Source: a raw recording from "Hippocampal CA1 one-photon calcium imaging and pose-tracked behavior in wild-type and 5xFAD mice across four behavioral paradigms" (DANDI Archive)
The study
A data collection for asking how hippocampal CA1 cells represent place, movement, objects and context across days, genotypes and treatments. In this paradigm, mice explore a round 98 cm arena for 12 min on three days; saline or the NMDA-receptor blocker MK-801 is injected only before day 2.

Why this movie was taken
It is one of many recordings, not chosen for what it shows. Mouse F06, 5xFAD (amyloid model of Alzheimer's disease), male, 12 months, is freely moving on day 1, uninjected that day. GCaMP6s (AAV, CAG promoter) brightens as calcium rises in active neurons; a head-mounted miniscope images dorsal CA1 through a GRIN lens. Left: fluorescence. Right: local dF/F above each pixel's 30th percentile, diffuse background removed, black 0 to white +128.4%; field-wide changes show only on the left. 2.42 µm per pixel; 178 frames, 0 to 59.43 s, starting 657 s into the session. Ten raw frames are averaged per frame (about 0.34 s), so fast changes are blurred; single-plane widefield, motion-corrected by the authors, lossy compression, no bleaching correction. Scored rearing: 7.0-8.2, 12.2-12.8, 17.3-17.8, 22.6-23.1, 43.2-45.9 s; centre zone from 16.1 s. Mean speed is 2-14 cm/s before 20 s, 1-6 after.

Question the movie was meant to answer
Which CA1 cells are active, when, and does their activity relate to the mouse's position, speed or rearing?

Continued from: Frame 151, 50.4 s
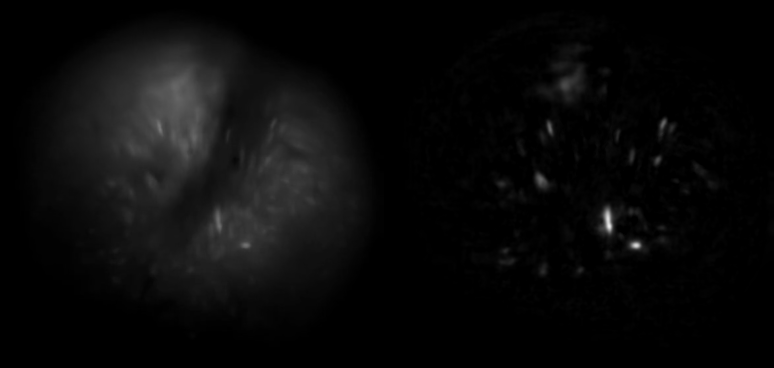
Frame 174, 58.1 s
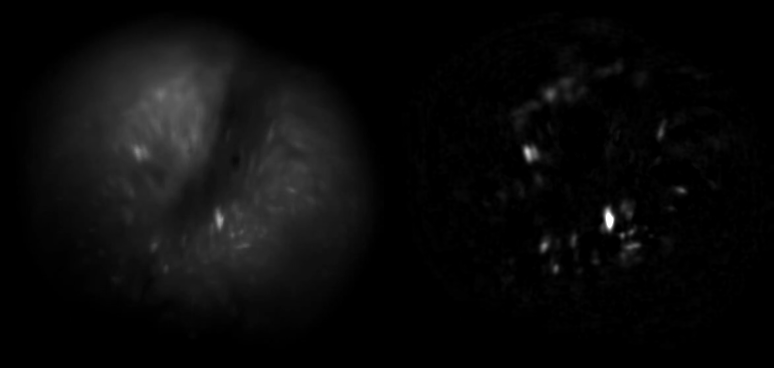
One CA1 neuron at the vessel's near edge fires in at least two bouts while most of the earlier ensemble decays. It reaches the top of the dF/F scale by 51.7 s and stays there to 58.1 s, but its raw fluorescence dips near 55 s and climbs to a second, higher peak at 56.4 s. The slow-moving mouse may be lingering in its place field, but an interneuron or a hyperactive cell is also possible. Its outline broadens as it brightens, so an overlapping neighbour may contribute; another neighbour joins by 53.1 s and then fades.

Between 55.4 and 56.7 s, cells switch on across both flanks: a compact one across the vessel, one near its lower end, and several small ones beside the sustained cell. Raw fluorescence rises by about 15% across the outer field over the same period, as the mouse begins to move a little faster. A broad increase in input and neuropil activity could produce both, but so could a focus change, and the number of cell onsets alone is within chance.

The diffuse patch does not simply fade. A second patch appears across the vessel's upper end by 51.7 s, and from 55.4 s the first extends away from the vessel into an arc. This progression favours a slow calcium event over stationary out-of-focus firing, although background subtraction could leave only the edge of a broader glow.

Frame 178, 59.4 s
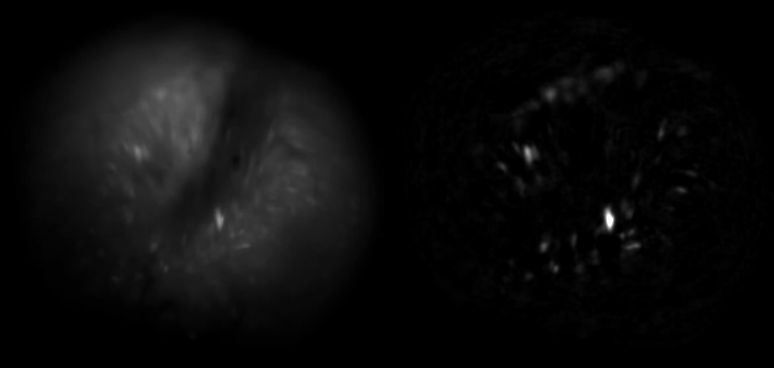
CA1 mostly lets its recent ensemble decay while a few new cells switch on. The compact cell across the vessel dims steadily, along with several small lower-flank cells, which fits calcium clearance after the onsets at 55.4-56.7 s. Beside the compact cell, a short streak appears by 58.8 s and a second small cell by 59.1 s. On the near flank, a faint elongated cell joins only at 59.4 s. These staggered onsets, without a rear, look like ordinary turnover.

The sustained cell at the vessel's near edge stays near the top of the dF/F scale, but its raw signal above baseline falls by nearly a fifth, so its firing is probably waning behind the clipping.

The arc's outer end, away from the vessel, fades while its middle and vessel-side parts persist. The suspected slow calcium event has therefore stopped advancing outward, although changing background subtraction could also reshape its edge. Without matched position traces, place coding remains a plausible but untested explanation for these ensembles.

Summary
CA1 pyramidal neurons fire sparsely under CA3 and entorhinal drive and local inhibition, and GCaMP6s reports each burst as a fast rise and slow decay. From 0 to 17 s, small ensembles on both sides of the vessel replaced one another every few seconds. Around 17 s, two neighbours across the vessel brightened. From 18.8 s their group surged. At first it brightened in place; after about 20 s calcium spread through adjoining tissue at roughly 20-30 µm/s. The surge peaked at 23.8-24.2 s and by 25.2 s had joined a separately recruited structure. Its core then shrank and resolved into strands (26.9 and 35.9 s), and it was almost gone by 45.7 s. It did not visibly cross the vessel, where ordinary turnover continued. A diffuse patch entered at the edge of view from 44.0 s, advanced toward the surge's old site and became an arc by the end. One vessel-edge cell stayed bright from 50.4 s to 59.4 s, firing in at least two bouts.

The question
Partly. The movie shows which cells were active and when: compare the ensembles at 0.0, 20.1, 35.9 and 59.4 s. It does not establish what they encode. Rearing is the best tested: onsets near 17.3 s began before the rear, and that ensemble did not clearly return at 22.6-23.1 s, one tilted cell aside. Many mostly faint cells switched on together at 43.7-44.3 s, early in the longest rear, but no other rear did this and the excess over chance depends on counting weak onsets. Across 2 s bins, mean cell activity outside the surge did not follow speed (r about -0.4, within chance). The surge followed centre entry (16.1 s) and began shortly before the slower period, but that happened once. Place remains untested without position, repeated visits and extracted cell traces.

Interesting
1. The surge outlasted ordinary transients and recruited neighbouring tissue, over about 230 µm including scattered glow. Its size and speed are close to micro-waves caused by viral GCaMP under the synapsin promoter (200-300 µm, 5-25 µm/s; PMC11265795). Similar events recur at the same site in this mouse's recording a month earlier, and appear in one of two wild-type mice but in neither of two other 5xFAD mice viewed for a minute each. Amyloid therefore does not seem to be required, and an effect of viral expression is more likely. Local spread is fairly certain; mechanism is not, because clipping and scatter hide single cells. Two-photon imaging with local field potential, lower expression and larger groups of littermates would test it.

2. The late patch advanced about 40 µm in under two seconds, then grew into an arc beyond the surge's upper end (44.0-59.4 s). Its travel and its rise of more than half in raw fluorescence favour a second slow calcium event over blood volume or a fixed out-of-focus source. My confidence is moderate. Longer recordings with a calcium-independent reference channel and focal-depth changes would test this.

3. The outer field brightened by about 8% at 47 s and 15% at 55.4-56.7 s, each with new cell onsets. Shared input with neuropil activation is possible, but so is a focus change. Confidence is low. Scattered onsets at 28.5-28.9 and 38.3 s were no denser than shuffled onsets, so they need no shared cause. Full-rate traces with simultaneous field recordings would test ripples.

